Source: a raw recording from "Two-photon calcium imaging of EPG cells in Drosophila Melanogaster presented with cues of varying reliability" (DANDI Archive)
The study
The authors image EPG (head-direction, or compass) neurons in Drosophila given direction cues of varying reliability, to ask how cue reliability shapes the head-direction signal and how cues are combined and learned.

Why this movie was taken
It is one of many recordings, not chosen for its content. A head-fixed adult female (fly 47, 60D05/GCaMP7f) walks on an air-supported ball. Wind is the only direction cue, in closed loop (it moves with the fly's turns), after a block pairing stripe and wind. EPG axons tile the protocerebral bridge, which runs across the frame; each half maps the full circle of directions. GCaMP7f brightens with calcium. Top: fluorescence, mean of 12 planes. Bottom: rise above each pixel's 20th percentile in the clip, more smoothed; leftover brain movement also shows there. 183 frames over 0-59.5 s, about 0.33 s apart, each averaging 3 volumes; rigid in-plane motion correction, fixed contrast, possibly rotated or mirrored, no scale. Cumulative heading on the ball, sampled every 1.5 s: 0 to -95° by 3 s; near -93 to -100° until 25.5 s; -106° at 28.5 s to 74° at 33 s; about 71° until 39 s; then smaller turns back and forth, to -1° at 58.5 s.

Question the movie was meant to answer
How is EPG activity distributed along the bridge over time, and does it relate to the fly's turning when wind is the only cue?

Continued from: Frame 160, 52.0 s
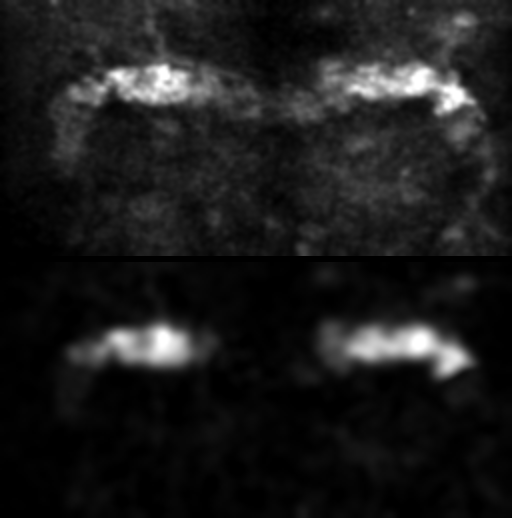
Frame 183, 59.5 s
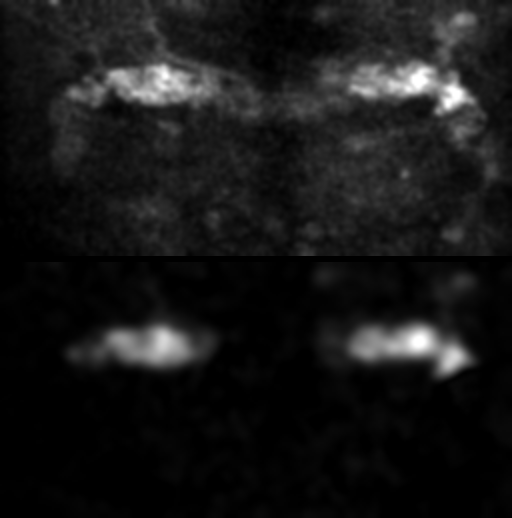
The compass holds one direction to the end, with no visible return of the blur seen at 51.3 s. The same EPG glomeruli stay brightest in both halves, while the outer glomerulus beside one peak only flickers. The bump dims by about a quarter and narrows, mainly on the midline flank in that half and along the lateral chain in the other. Recurrent excitation and inhibition probably sustain the bump with weaker drive, though steady anchoring by wind would look the same.

The bump does not follow the fly at first: sampled heading falls from 32° at 52.5 s to -1° at 55.5 s, while the peaks stay put. After that both are steady. Heading at 58.5 s (-1°) nearly equals that at the start, and the bump is again within about 15° of its opening position: one peak near the middle of its half, the other farther out with activity toward the tip. Over the last 20 s heading has drifted back by about 70° with almost no lasting movement of the bump, so the mismatch that arose before 6.5 s has been cancelled. Wind could have restored the original relation, but a single match may be chance.

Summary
EPG axons carry the fly's compass as one calcium bump in each half of the bridge. Matched movement of both bumps marks rotation. Known recurrent excitation and inhibition probably sustain them, while PEN neurons push them during turns; neither is imaged separately. At 0 s one peak sat mid-half and the other farther out. As the fly turned to -95° (0-3 s), both shifted the same way along the bridge, by about 115-155°; a further step at 5.2-6.5 s, with no sampled turn, brought the total to 165-205°, re-entering at the opposite ends. Activity then held, with small wobbles, and faded until about 20 s. During the large positive turn (28.5-33 s) the bump brightened and swung back 150-180°, with a brief reversal at 31.1 s, to about its opening place. It narrowed, dimmed and stayed put to 39 s, then brightened as turning resumed. Brief swings out and back followed (42, 45-47 and 50-51 s); the bump blurred at 51.3 s and refocused by 52.0 s. It ended close to its opening position, with heading back near 0°.

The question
Partly answered. Activity is distributed as one bump per half, several glomeruli wide and moving in step, and it often relates to turning. It shifts with the negative turn, stays nearly steady with steady heading (6.5-26.5 s, 33-39 s), and follows the 180° positive turn at nearly full size. The swing at 42 s coincides with a heading dip, and that at 51.0-51.7 s with a positive turn. Overall activity also rises when turning starts and falls when it stops. The match is imperfect: the first turn was over-counted, the step at 5.2-6.5 s and the reversal at 31.1 s have no matching sampled turn, and the 70° decline in heading after 39 s left almost no lasting movement. Heading every 1.5 s is too coarse to test fast shifts. Because wind moves with the fly, the movie cannot separate wind anchoring from self-motion.

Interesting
First, the bump's relation to heading slips by about 70-80° within the first 6.5 s, survives the large turn, and is cancelled after 39 s, so that bump and heading both end where they began. Fairly sure of the mismatch, unsure of the cause. It is not special to wind: in another recording of the same fly with only a stripe, the bump moved well over 100° for heading changes of some tens of degrees, and crept on while heading was constant. Test: compute the bump-heading offset from full-rate data, then rotate the wind independently of turning.

Second, the bump blurred across nearly the whole ring at 51.3 s and refocused within 0.7 s. Inhibition may have weakened briefly, or inputs conflicted. A fast turn blurred by averaging is possible, and in a recording of another fly the bump lost focus mainly when it moved fast; but the faster shift here at 31.7 s did not scatter it. Low confidence. Test: use unaveraged volumes with ball velocity, and silence Delta7.

Third, a spot beyond one lateral tip, apparently joined to it by a thin process, is bright at 11.4 and 31.4 s, when the outer glomeruli are active, and dim at 0.0, 45.4 and 59.5 s. After 31.4 s it takes over a second to lose half its signal, while the outermost axons lose more than half within one frame. Slow calcium suggests a cell body of the EPG cells serving them. Fairly sure of the association, unsure of identity. Test: label single cells.

